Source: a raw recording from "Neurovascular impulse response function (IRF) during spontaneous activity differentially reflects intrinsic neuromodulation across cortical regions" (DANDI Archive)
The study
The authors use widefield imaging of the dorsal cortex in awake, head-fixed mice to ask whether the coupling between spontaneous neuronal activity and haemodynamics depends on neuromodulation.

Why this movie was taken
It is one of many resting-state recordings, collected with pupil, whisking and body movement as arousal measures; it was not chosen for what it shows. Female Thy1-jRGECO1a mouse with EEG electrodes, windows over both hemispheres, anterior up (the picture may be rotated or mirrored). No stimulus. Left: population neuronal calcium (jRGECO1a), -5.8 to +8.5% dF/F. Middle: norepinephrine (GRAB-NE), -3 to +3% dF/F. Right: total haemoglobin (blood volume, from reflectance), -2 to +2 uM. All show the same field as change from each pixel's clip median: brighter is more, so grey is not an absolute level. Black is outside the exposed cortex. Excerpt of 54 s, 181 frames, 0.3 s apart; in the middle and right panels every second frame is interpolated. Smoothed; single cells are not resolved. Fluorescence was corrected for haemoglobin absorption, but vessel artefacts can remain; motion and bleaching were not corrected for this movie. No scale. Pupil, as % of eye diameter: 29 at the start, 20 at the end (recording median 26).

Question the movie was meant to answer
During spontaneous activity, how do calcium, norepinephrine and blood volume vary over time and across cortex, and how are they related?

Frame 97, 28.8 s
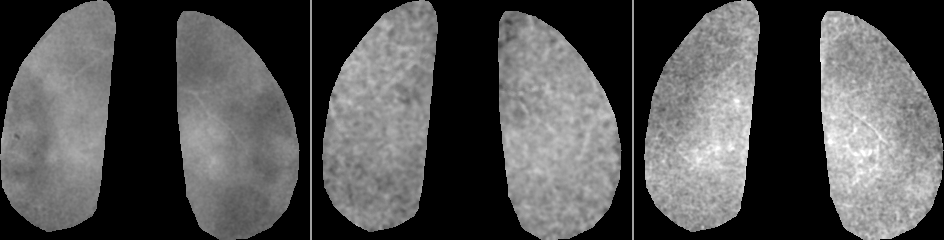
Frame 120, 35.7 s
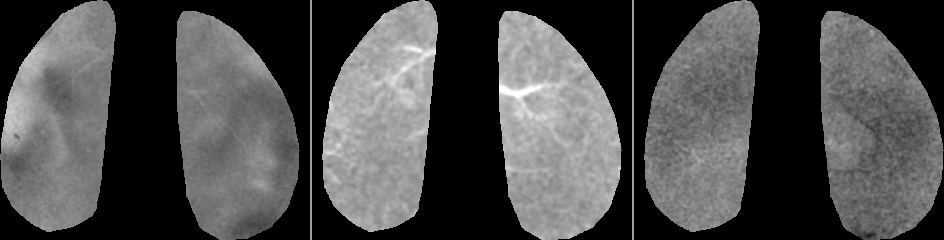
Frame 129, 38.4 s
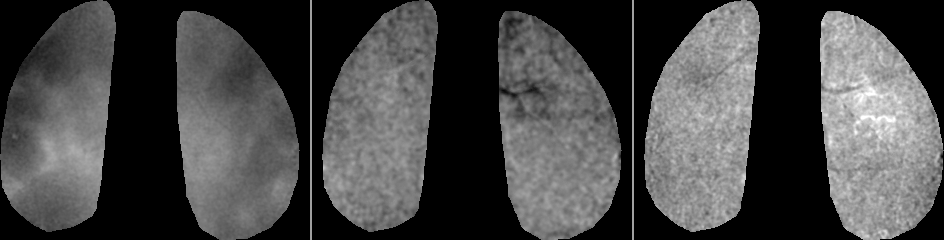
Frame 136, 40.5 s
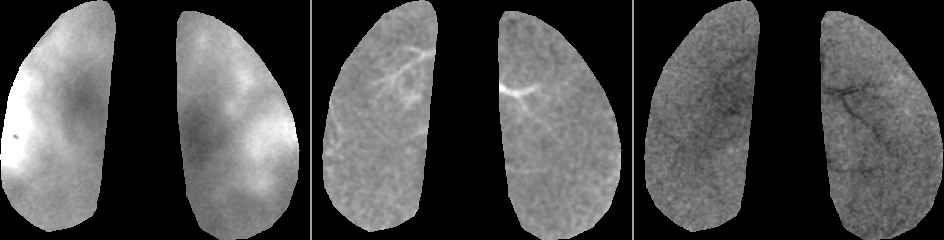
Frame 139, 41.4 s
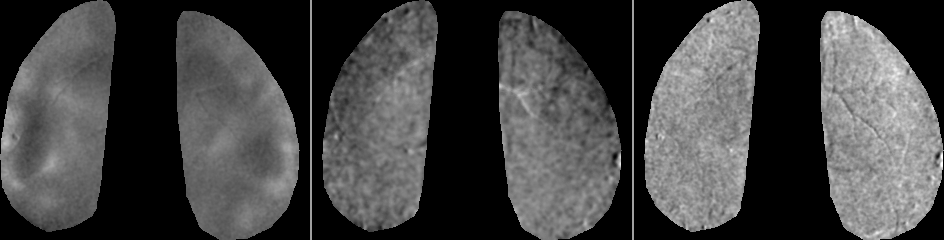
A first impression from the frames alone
Separate tortuous arteriole arcades light up one at a time, mostly in one hemisphere. Seen: crooked branching vessels fill selectively in three different places on three occasions. At 38.4 s a short zigzag chain brightens far more than the tissue beneath it, and no equal chain is seen opposite. The notes describe the first and third events but not the 38.4 s chain. Tortuous, interconnecting surface vessels are typical of pial arterioles (established knowledge). Inference: each event may be dilation of one arterial subtree conducted back to the surface, so the pial network could act as switchable modules. The absent partner, though calcium was often bilateral, may mean unequal vascular gain, or simply poorer focus or window clarity on the other side.

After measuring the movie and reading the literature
Branching surface arteries brighten in turn, on both sides
In three short episodes crooked vessels on one side of a resting mouse's brain surface fill with blood for a second or two, in two of three after matching nerve-cell activity; in the same two a fainter partner fills on the other side, where blood-volume signals are weaker throughout the clip.

In a quiet mouse with a small pupil, crooked branching surface vessels brighten in the blood-volume map at about 29.4, 38.4-39.0 and 50.4-51.0 s. All three of three are real: each exceeds flanking tissue by 0.7-0.9 uM, without dark flanks, and in its own box ranks first or second of 89 frames under identical selection. On neighbour contrast alone the ranks are less striking (7, 7, 3).

Two parts of the first description fail. The arcades are not all separate: 45% of the 38.4 s zigzag coincides with the 51.0 s arcade, and each is partly active in the other's event. Nor is the partner absent: a left chain is found in two of three events, at 29.4 s and at 39.0 s, one real frame after the right zigzag, each ranking first in its box. At 51.0 s no left chain stands out (rank 11).

The right-left difference is mostly standing. Blood volume fluctuates 1.5-1.7 times more on the right in mirrored areas, calcium equally, and the main event frames are not outliers, although 38.4 s ranks 5 of 91. A similar bias appears in the same mouse's second run and in Thy1_332, but not Thy1_280. Whether it is optical or vascular is untested.

The evidence on cause is mixed. The third event's map does not match preceding calcium significantly on either side, and a held-out calcium model misses the right-side amplitude in all three events. On the right the first two events do match (r 0.82 and 0.75-0.79; no mistimed calcium window as high), and across all frames correct timing beats mistimed calcium in 78-97% in four movies. So coupling to local activity is the best general account; it is correlational, and amplitude is left open to vascular or neuromodulatory influence.

Conduction from depth to surface is undecided: tissue peaks before vessel in two events and after it in one, with real frames 0.6 s apart. Published work reports retrograde spread along pial arteries and variable onset order in cortex, so neither order would surprise.

Tortuous arcades are clear in three of four other movies, including the mutant-sensor mouse, and weak in the fourth. Median subtraction, smoothing and sparse sampling could exaggerate the on-off, one-at-a-time look, but do not create vessel shapes. The source paper could not be found; its record does not mention arcades. I claim only three events in one clip of one mouse: probably ordinary hyperaemia in pial arterioles, seen unequally in two hemispheres.

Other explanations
1. Retrograde conduction to the surface (first reader): cannot be tested at 0.6 s. Order is inconsistent: tissue peaks first in E1 (28.2 vs 29.4 s) and E3 (50.4 vs 51.0 s), vessel contrast first in E2 (38.4 vs 39.0 s). A published speed of about 1.6 mm/s crosses about 1 mm in one frame. About 50% that it contributes.
2. Switchable independent arterial modules: about 5%. Against: E2/E3 share vessels, partial co-activation, partners opposite in 2 of 3.
3. Vascular event independent of calcium: about 15%. For: amplitude not predicted, E3 location match not significant. Against: E1, E2 match.
4. Motion: about 3%.
5. Left optical gain or focus as the reason for fainter left chains: about 50%. For: the same asymmetry in the second run while calcium is not right-biased. Against pure blur: low-pass Hb is also lower on the left.
6. Norepinephrine pattern: no arcade-shaped GRAB pattern seen by eye; not measured, and GRAB vessel artefacts limit it.

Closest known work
NEAREST: PMC7481125 (opened): awake mouse, whisker stimulus; total Hb spreads retrogradely from arteriole to upstream pial artery, about 1.6 mm/s, in widefield intrinsic imaging. Same: Hb rise along pial arteries. Differs: evoked, timing resolved. Left as new here: only that at rest several overlapping arcades are seen in turn, with unequal visibility between hemispheres, in one 54 s clip.
PMC8270975 (opened, passages): pial and penetrating arterioles dilate after local calcium; onset order varies between arbors. Differs: two-photon, evoked.
PMC11785022 (opened, passages): resting blood volume and pial arteriole vasomotion, high left-right HbT coherence. Differs: ROI means, no arcades.
PMC11931294 (opened, passages): awake 2D-OIS with pial artery, vein and parenchyma separated. Differs: locomotion-triggered, one hemisphere.
PMC11023696 (opened, passages): widefield pial vasomotion, spontaneous and entrained. Differs: synchrony, not local arcades.
PMC7673396 (opened, passages): resting-fMRI lag as local haemodynamic response; background.

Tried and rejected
Whole-hemisphere ridge segmentation swept in window edges; replaced by boxed single-frame segments. A high-pass percentile did not single out the events. Largest connected bright ridge found 29.4 s (183 px, rank 1) and 38.4 s (120 px), but not 51.0 s in its top seven. The shifted-shape null was too permissive and was replaced by a same-selection null. Per-event ROI lag correlations were low (maximum 0.22-0.36). Mirror fit is approximate (mean calcium r 0.58; 14,456 of 19,718 right pixels matched); far-lateral E3 was not compared. Diameters, direction of dilation and optical sharpness could not be measured. Processing: pixel-median subtraction makes 'brightening' relative to the clip and can show a return from constriction as a rise; smoothing widens and merges vessels; every second Hb frame is interpolated, so only real frames were used; the 0.6 s sampling can turn gradual spread into 'one at a time'. None of these makes a vessel shape on its own. The authors' conversion to Hb could scale the hemispheres unequally.

